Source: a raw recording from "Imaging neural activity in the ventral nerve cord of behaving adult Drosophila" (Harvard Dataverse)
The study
The authors open the dorsal thorax of adult flies so that nerve cord neurons can be imaged by two-photon microscopy while the legs move. They record from whole populations and from sparse ascending and descending neurons.

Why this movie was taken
It is one of many trials collected to assess Moonwalker Descending Neurons (MDNs), whose artificial activation was already known to make flies walk backwards but whose natural activity was unknown. A tethered female expressing GCaMP6s and tdTomato in MDNs stands on a ball. Left: x-z cross-section of the neck connective; cyan GCaMP6s (calcium), red tdTomato (activity-independent), white both; 0.145 µm/px horizontally, depth scale unknown. Spots are not individually identified; left/right is unrecorded. Right: simultaneous infrared side view, yellow tint marking moved pixels, black where video is missing (it covers 1.0-289.5 s). 300 frames, 0.968 s apart, 0-289.5 s. Air puffs at 20.2, 159.3, 168.0, 175.7 and 230.8 s. Each image averages two scans, smoothed, without motion correction, so shared shifts suggest tissue motion; steps and walking direction are not resolved. No control group; the trial may be uneventful.

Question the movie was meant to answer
Does calcium in these axons change, and how do any changes relate to the fly's behaviour?

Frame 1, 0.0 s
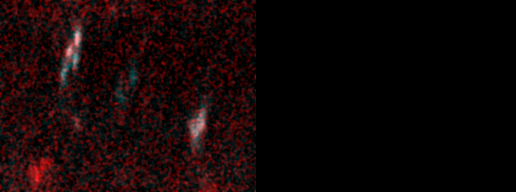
The neck connective carries the axons of Moonwalker Descending Neurons (MDNs) from the brain to the ventral nerve cord, where their output reaches leg circuits. Other work describes four MDNs, two on each side of the midline (PMC13001486), and driving them makes a fly walk backwards. In normal use they probably turn brain signals, such as touch or a looming threat, into a retreat command (PMC7710706). Spikes travelling down an axon open voltage-gated calcium channels, and GCaMP6s brightens as it binds the incoming calcium. It fades over a second or more, so it reports bouts of firing rather than single spikes or steps. tdTomato does not sense calcium, so a rise in GCaMP6s without a matching tdTomato rise would suggest activity rather than movement. The trial asks whether that happens spontaneously, during leg movement, or after air puffs.

At the start, two well-separated groups of profiles, roughly 18 µm apart across the connective, carry both proteins; one contains at least two strands, probably neighbouring axons. Fainter profiles between them show mostly GCaMP6s, and a deeper patch is almost purely tdTomato, so its identity is uncertain. The visible GCaMP6s is only a starting level, since resting calcium and expression both contribute. No puff has come and the fly is not yet on video, so its behaviour is unknown.

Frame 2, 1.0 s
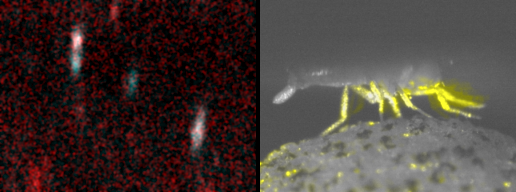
The fly is already moving its legs as the video begins, 19 s before the first puff, so this movement is self-generated or at least not triggered by a puff. Motion marks cover most visible legs, and those at one end, probably the front pair, are smeared by fast swings. Marks on the ball are patchy, so walking cannot be told from leg movement in place.

The MDN axons show no convincing calcium rise alongside it. The two outer profiles still carry GCaMP6s and tdTomato together, and the middle one remains mostly GCaMP6s. Leg movement alone therefore does not obviously recruit these neurons here, though one frame cannot exclude weak firing.

The earlier reading of two neighbouring strands now looks doubtful: that profile and the middle one were both doubled with a similar offset and are now single, so the averaged scans probably caught the same axons in two positions as the connective moved.

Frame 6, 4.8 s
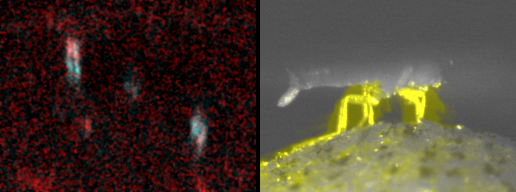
The fly is now driving the ball with its legs, well before any puff. Front and rear leg groups change posture from frame to frame, and motion marks have spread from scattered specks to most of the visible ball. Ball movement suggests walking or pushing rather than leg movement in place, though its direction is unresolved.

The MDN axons still show no shared calcium rise. By 4.8 s the deeper outer profile carries relatively more GCaMP6s than tdTomato, but partly because tdTomato has weakened, while the middle profile fades. Weak firing in one axon is possible, but tissue motion through the scan explains these opposing changes as well. The command to move the legs probably comes from other descending neurons and nerve cord circuits.

Doubling now strikes the outer profiles at different moments, which still fits motion because different depths are scanned at different times.

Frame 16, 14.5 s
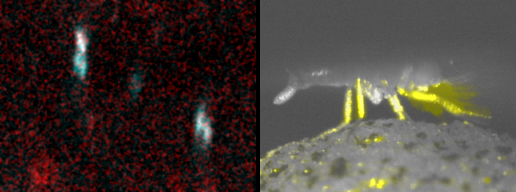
The MDN axons gain calcium during this walking bout and are still bright as it ends. In both outer profiles GCaMP6s climbs by 9.7 s and stays about one and a half times its opening level through 14.5 s, while their tdTomato is on average little changed and the middle profile does not follow. The rise is slow and shared, so it looks like gently increased firing in both groups rather than a burst, and with no puff yet it is spontaneous.

The fly walks or pushes the ball until at least 12.6 s, then nearly stops by 14.5 s. The ball is almost free of motion marks by then and several legs stand planted, while the probable front pair still sweeps, stretched out ahead of the body. That may be reaching or probing, but no target is visible. The nerve cord can evidently keep one leg pair moving after locomotion ends.

At 12.6 s all three profiles are doubled by about 2 µm, confirming shared connective motion, and the outer ones are single at 14.5 s. Calcium is raised at both moments, so scan overlap does not explain it. Whether the neurons responded to walking, to a particular kind of step or to the approaching stop cannot be told from one bout.

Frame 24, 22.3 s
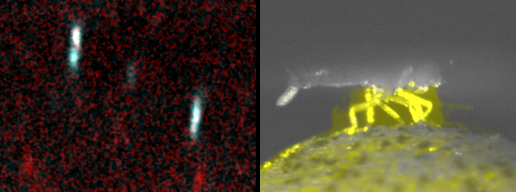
Both outer MDN groups lose calcium after the stop, then regain it as the fly starts to drive the ball around the first air puff. GCaMP6s falls to about half its 14.5 s level by 17.4 s, while only the probable front legs sweep. By 18.4 s more legs step and the ball moves briefly, then largely settles by 19.4 s. After the 20.2 s puff, all visible leg groups change posture and the ball is heavily marked at 21.3 and 22.3 s.

GCaMP6s peaks at 21.3 s in both groups, more than one and a half times its 19.4 s level, and is only slightly lower at 22.3 s. tdTomato stays level or rises far less at the peak. The deeper profile is doubled at both 18.4 and 21.3 s, yet its GCaMP6s is clearly higher at 21.3 s, so scan overlap alone does not explain it. The middle profile does not follow.

The climb began at 18.4-19.4 s, before the puff, and its peak only matches the spontaneous level at 14.5 s. The puff, the renewed movement or both may have recruited MDN firing; one trial cannot separate them, and the walking direction is unknown.

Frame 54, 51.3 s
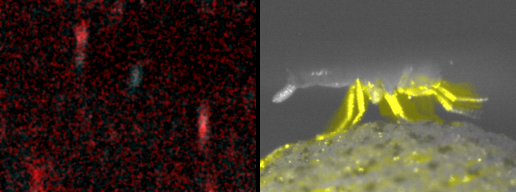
The MDN calcium rise seen around the puff does not last, and a second, unpuffed rise follows 12 s later as walking ends. In both outer axons GCaMP6s halves by 26.1 s while the fly is still driving the ball, and keeps falling to 31.0 s. It then climbs about threefold by 32.9 s, just as the ball slows, and ebbs while the fly stands from 33.9 to 36.8 s. Once ball-driving resumes near 39 s it sinks further, and from 46.5 to 51.3 s the profiles are mostly tdTomato although the legs and ball move strongly.

Locomotion in general therefore seems not to drive these axons. The rise at 32.9 s shows that a puff is not required either, and its timing suggests firing in the last moments of a walking bout, perhaps with a particular step or a brief retreat; direction is unresolved.

The persistent tdTomato argues against simple loss of the outer axons from view, and the middle profile keeps its GCaMP6s. Reduced MDN firing is plausible, but depth shifts or some bleaching could contribute to the long decline.

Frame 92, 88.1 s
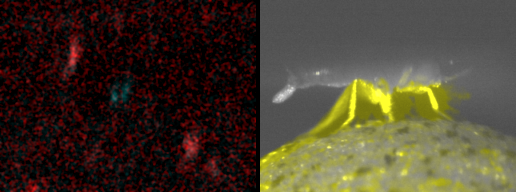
Both outer MDN groups show a strong calcium rise about 43 s after the last puff, so a puff is not required. GCaMP6s is only modestly recovered at 57.1 s while the fly drives the ball. It then roughly triples between 60.0 and 62.9 s, while the legs are still stepping, and is near its peak at 63.9 s as the ball stops and only the probable front legs sweep. It has dropped by about half by 67.8 s, when the ball moves again. A second, smaller rise appears at 74.5-76.5 s late in the next bout; GCaMP6s is then very low from 81 to 88.1 s.

The pose at 82.3 s resembles that at 63.9 s, so neither front-leg sweeping nor standing alone predicts the signal, and 88.1 s repeats locomotion without it. As at 32.9 s, the strongest firing came in the last seconds of a bout, perhaps with a brief retreat before the stop. Both groups probably share a brain input. tdTomato brightens too near 63 s, but much less, and the weakly changing middle profile argues against general brightening.

This recovery weakens bleaching as the explanation for the earlier loss. The shallower group's two segments differ in GCaMP6s-to-tdTomato balance while the deeper profile is single, so my dismissal of neighbouring axons was too firm.

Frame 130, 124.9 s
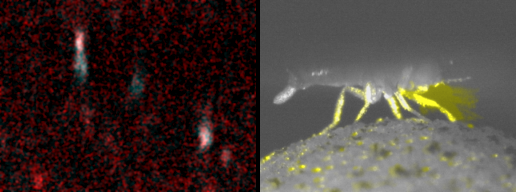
Both outer MDN groups go through two smaller calcium rises, near 93 and 101 s, and then a long, strong one, all without a puff. GCaMP6s is low from 105.5 to 110.4 s, first while mainly the probable front legs move and then during vigorous ball-driving. It climbs steeply from 113.3 to 115.2 s, stays high until about 122 s, the longest bout so far, and has lost more than half by 124.9 s. tdTomato rises far less, and the middle profile and the tdTomato-rich patch do not follow.

The behaviour during the bout is unusual. From 116.2 to 118.1 s the rear legs are thrown back behind the body; at 117.1 s one sweeps level with the abdomen tip while the ball is nearly still, and at 119.1 s rear legs again reach far back as the ball moves. MDNs act most strongly on the hindlegs: driving them gives longer, higher hindleg strides, and one target neuron lifts the hindlegs (PMC7710706). The posture therefore fits MDN output, though hindleg grooming or kicking could look the same and calcium rose before it.

The groups rising together points to shared brain input, or to the electrical coupling reported between MDN cell bodies (PMC13001486). Calcium stays high for about a second after the ball stops near 121 s.

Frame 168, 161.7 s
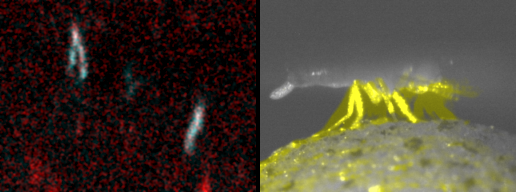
Both outer MDN groups go quiet, rise strongly without a puff as the fly stops, fall, and rise again at once after the second puff. GCaMP6s makes a small rise near 132.6 s and is low at 137.5 and 138.4 s while the fly steps and drives the ball. It begins to climb at 139.4 s, during the last ball movement, and has about doubled again by 140.4 s as the ball stops. It stays high, and in the shallower group still climbs, until 143.3-144.2 s, with all visible legs planted. The outer profiles are single at both 137.5 and 143.3 s, so scan overlap does not explain the jump.

Firing therefore started around the stop and probably continued for a few seconds of standing, because leftover calcium should only fade. My idea that locomotion is permissive is weaker.

The signal is still raised at 149.1 s as stepping resumes, then falls by 155.9 s. The fly is standing still when the 159.3 s puff comes. By 160.7 s it drives the ball vigorously and GCaMP6s has risen steeply in both groups; at 161.7 s it is about two and a half to three and a half times its pre-puff level. Both puffs so far preceded a rise, and this one came from quiet, although spontaneous events are frequent.

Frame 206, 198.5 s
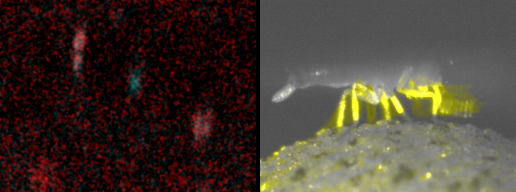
Both outer MDN groups go quiet, rise after the third puff, then decline through the fourth puff and beyond. The response to the second puff has faded by 166.5 s, and at 167.5 s, when only the probable front legs sweep, GCaMP6s is very low. The third puff at 168.0 s sets the fly driving the ball at once, yet GCaMP6s barely changes until 169.4 s. It then climbs step by step to a peak at 173.3-174.3 s, more than five times its starting level in both groups. tdTomato is also brighter at the peak, but gains much less, and the middle profile does not follow.

This slow climb differs from the steep rise after the second puff. A peak 5-6 s after the puff points to sustained or repeated firing during the movement that followed rather than a single brief volley.

At the fourth puff, 175.7 s, calcium is still high from this event. It does not rise again; it only falls while the fly drives the ball hard, so that puff gave no visible response. GCaMP6s is very low from about 191 to 198.5 s despite strong ball movement at 192.7 s. MDN calcium again does not track locomotor vigour, leaving movement type or brain state as plausible drivers, with the puff as a possible but not sufficient trigger.

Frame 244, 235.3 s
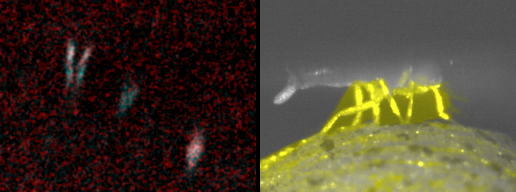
Both outer MDN groups fire in two unpuffed bouts and then respond clearly to the fifth puff. The first bout comes at 205.2-207.2 s, when GCaMP6s roughly doubles while the fly drives the ball vigorously, and fades by 211.1 s as only the probable front legs sweep. The second begins at 214.0 s, within a second of the start of ball-driving, and stays high for about 10 s, to 223.6 s, through uneven stepping and into the stop. GCaMP6s then decays with a half-time of roughly 3 s while the fly stands. The outer profiles are single at 211.1, 222.7 and 229.5 s and the middle one does not follow, so scan overlap is a poor explanation.

The fly is motionless at 229.5 s. The puff at 230.8 s is followed by vigorous ball-driving, and by 231.4 s GCaMP6s has jumped to nearly twice its previous level in the shallower group and about three times in the deeper one. It holds at 232.3 s and has largely faded by 235.3 s, although the ball is moving hard again. Such a rapid rise from rest strengthens the puff link, but puff and movement start together, so either could be the cause.

The shallower group's doubled copies at 235.3 s each repeat the tdTomato-rich and GCaMP6s-rich segments, which fits two neighbouring axons moving together.

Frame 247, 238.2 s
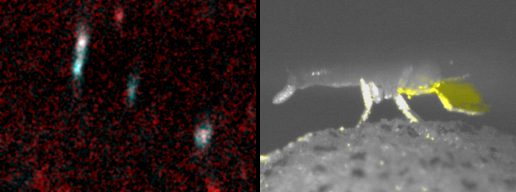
The fly ends its ball-driving bout in about 2 s, and calcium in both outer MDN groups rises modestly as it stops. At 236.2 s several legs are still stepping and the ball moves strongly; both slow by 237.2 s. At 238.2 s the mid-body and rear legs are planted, the ball is almost still and only the probable front legs sweep ahead.

The puff-related calcium has faded by 236.2 s, and GCaMP6s is then higher in both groups by 238.2 s, by about half. The profiles are single throughout the last three moments, and the middle one does not brighten, so scan overlap is a poor explanation, though a depth shift could contribute.

Because the signal rises while movement fades, leftover calcium from stepping cannot fully explain it. That favours firing around a stop, as at 140.4 s. GCaMP6s responds slowly, however, so firing may have begun during the last steps. At 7.4 s after the puff, a direct brief response is unlikely.

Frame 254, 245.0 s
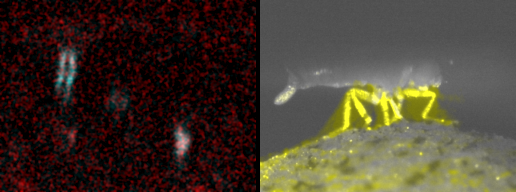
Both outer MDN groups keep their raised calcium while the fly stands completely still, so these axons can apparently stay active without leg movement. The probable front legs lower after 238.2 s and are set down by 240.1 s; the ball and the other legs do not move until about 244.0 s. Over these five seconds GCaMP6s in the shallower group dips only briefly and stays well above its 236-237 s level. In the deeper group it dips, then rises by about a third between 240.1 and 242.1 s with little matching tdTomato change. The shallower group's own small rise over that time is matched by tdTomato, so it counts for less.

Calcium left over from the bout should fade: after earlier peaks GCaMP6s halved in about three seconds. Holding its level therefore suggests continued low firing. The profiles stay compact and the middle one does not brighten, although a small depth shift could contribute.

Ball-driving begins by 244.0 s and is vigorous at 245.0 s, when GCaMP6s has started to fall. Firing before movement could reflect preparation, a subthreshold command or simply a waiting state, but one sequence cannot show that it triggered the bout.

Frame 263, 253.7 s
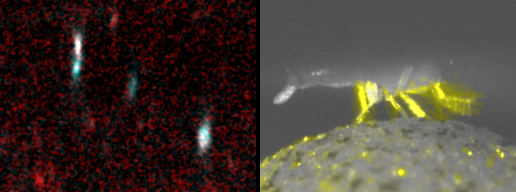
Both outer MDN groups lose calcium during one bout of walking or pushing and stay quiet at its end, then rise around a second, brief bout, with no puff for nearly 23 s. The fly drives the ball hard at 245.9 s, slows at 247.9 s, pushes hard once more at 248.9 s, and is nearly stationary at 249.8 and 250.8 s while the probable front legs sweep ahead. GCaMP6s falls through the bout and stays low relative to tdTomato at the stop. At 251.7 s the legs step again and the ball moves strongly, yet relative GCaMP6s is still low; by 253.7 s, as the ball slows, it has nearly doubled in both groups.

The deeper profile was also compact at 249.8 s, so its new GCaMP6s excess is not just sharper alignment, and tdTomato changes much less. The middle profile does not follow. GCaMP6s lags firing, so the neurons probably fired during or just after the burst.

The quiet stop near 249.8 s weakens my 238.2 s idea that stopping itself recruits MDNs. Movement type or shared brain input remains plausible.

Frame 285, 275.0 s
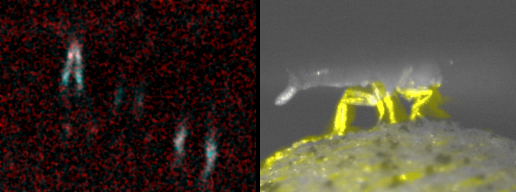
Both outer MDN groups lose calcium during one locomotor bout, then rise again as the fly stops and stands, more than 34 s after the last puff. The signal of 253.7 s has faded by 257.5 s and stays low relative to tdTomato at 260.5 s, although the fly is driving the ball. The ball has nearly stopped by 264.3 s. GCaMP6s climbs from that moment, peaks at 266-268 s with all visible legs planted, and reaches roughly twice its walking level. The outer profiles are single at both 260.5 and 268.2 s while the middle one does not clearly follow, so scan overlap alone is a poor explanation.

Most of this rise happens while the legs and ball are still, so it is not leftover calcium. Firing probably began around the stop and continued for a few seconds, which supports the sign at 238-244 s that MDNs can be active without stepping, through subthreshold drive or a waiting-related brain state.

GCaMP6s ebbs but remains raised at 271.1 s in the same posture, and it is still raised at 275.0 s when ball-driving is vigorous again. Earlier motionless moments had low signal, so stillness is not sufficient.

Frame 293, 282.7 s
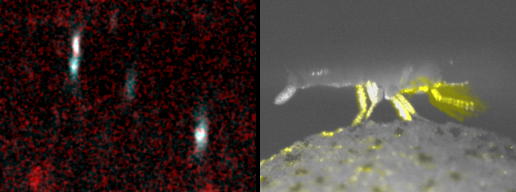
Both outer MDN groups fire a strong bout during intermittent walking or pushing, about 50 s after the last puff, and have only begun to quieten as the fly stops. The fly drives the ball hard at 275.9 and 277.9 s while GCaMP6s is intermediate. By 278.8 s GCaMP6s is higher in both groups with the ball still moving strongly. It climbs on at 279.8 s and peaks at 280.8 s, when the ball almost pauses, at a level similar to the other large events of the trial. Stepping resumes by 281.8 s. At 282.7 s the mid-body and rear legs are planted, only the probable front legs sweep, and GCaMP6s has fallen by about a quarter.

tdTomato brightens too toward the peak, especially in the deeper group, so a depth shift contributes, but GCaMP6s gains more and the middle profile does not follow.

At 280.8 s one rear leg is stretched back onto the ball while the ball barely moves, recalling the backward rear-leg throw near 117 s, which also came with high calcium. That suits MDN control of the hindlegs, but two cases are too few and direction is unresolved. Similar ball-driving thus accompanies intermediate and high calcium within a few seconds, so a change in movement type could be what recruits shared brain input.

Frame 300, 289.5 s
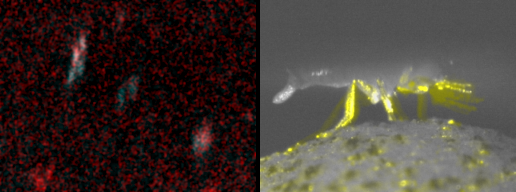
Both outer MDN groups lose calcium in the last seconds, with one modest rise as the fly stops. The fly drives the ball at 283.7 and 284.7 s, slows by 286.6 s and nearly stops at 287.6 s while the probable front legs sweep. GCaMP6s is about 40% higher in both groups at 286.6 s than a second earlier, but the profiles have just become single again, so steadier tissue may explain part of it. Stepping resumes by 288.5 s, yet GCaMP6s falls and tdTomato dominates the deeper group then and at 289.5 s.

Across the trial, MDN calcium does change, in both outer groups almost together, which suggests shared brain input or electrical coupling. It does not track locomotor vigour: strong rises accompanied movement, stops and stillness, and many came without a puff. Rises followed four of the five puffs, steeply when the fly had been motionless (159.3 and 230.8 s); only the fourth, arriving while calcium was already high, gave none. Puffs also started movement, so touch and movement cannot be separated. Several rises peaked as a bout ended, which would fit brief retreats or stopping, but unresolved walking direction and the lack of a control leave this untested here.

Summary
MDN axons carry commands from the brain through the neck connective to leg circuits in the ventral nerve cord. Spiking admits calcium, which GCaMP6s reports over seconds; tdTomato helps reveal tissue motion. The fly alternated between ball-driving, front-leg sweeping and standing still. GCaMP6s in the two outer groups rose and fell almost together (correlation 0.93) while the middle profile stayed flat, which suggests shared brain input or the electrical coupling reported between MDNs (PMC13001486). It climbed slowly during the first bout (to 14.5 s) and rose around the 20.2 s puff. Strong unpuffed rises followed near 33, 63, 101, 114-122, 140-144, 205, 214-224, 253.7, 266 and 280 s. Rises also followed the second, third and fifth puffs, steeply at 160.7 and 231.4 s when the fly had been motionless, but not the fourth. Vigorous locomotion repeatedly coincided with low calcium (46.5, 88.1, 192.7 s). Several rises peaked as a bout ended, and one (114-122 s) accompanied rear legs thrown back behind the body. MDN activity therefore came in intermittent bouts, probably gated by something more specific than leg movement.

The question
The movie answers this partly. Calcium very probably changes: GCaMP6s rose severalfold in both outer groups and recovered repeatedly, while tdTomato changed much less and the middle profile did not follow. The clearest comparisons are 137.5 with 143.3 s, 211.1 with 222.7 s, and 260.5 with 268.2 s, because the outer profiles were single at each, although depth shifts remain possible. The relation to behaviour is only partly resolved. Locomotor vigour does not predict calcium. Puffs are not necessary, but four of five were followed by a rise, more than expected if the same puff times are shifted at random through the trial. Ball-driving started from a still ball after three puffs, each time with a rise; of nine such starts without a puff, only two (213.0 and 251.7 s) brought a strong one. Puff and movement began together, so touch cannot be separated from the movement it evoked, and in another fly's trial a puff that started walking gave only a small rise. Retreat cannot be tested without walking direction, and one trial without controls cannot show cause.

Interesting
1. MDN calcium rose or held while the fly stood still (140-144, 238-244 and 264-268 s), although it elsewhere halved in about 3 s. This could reflect a stop-related signal, preparation or a command too weak to move the legs. Confidence is moderate that firing continued in stillness and low on its meaning: the quiet stillness at 229.5 s and quiet stop at 249.8 s are counterexamples. Align many stops and starts to faster, motion-corrected recordings with tracked ball rotation, then silence MDNs during stillness.

2. The shallower group often contains tdTomato-rich and GCaMP6s-rich segments, repeated in both copies at 235.3 s. Both segments brighten during events, so two neighbouring axons with different expression fit better than two with different activity. Confidence is moderate for two axons. Label single MDNs and image both at fixed depth.

3. The middle profile carries mostly GCaMP6s and does not follow the outer groups, here or in another trial of the same fly. It may be another neuron type or an MDN branch with little tdTomato. Confidence is high that it behaves differently and low on identity. Trace it anatomically in the same fly, then compare its calcium during tracked backward walking.

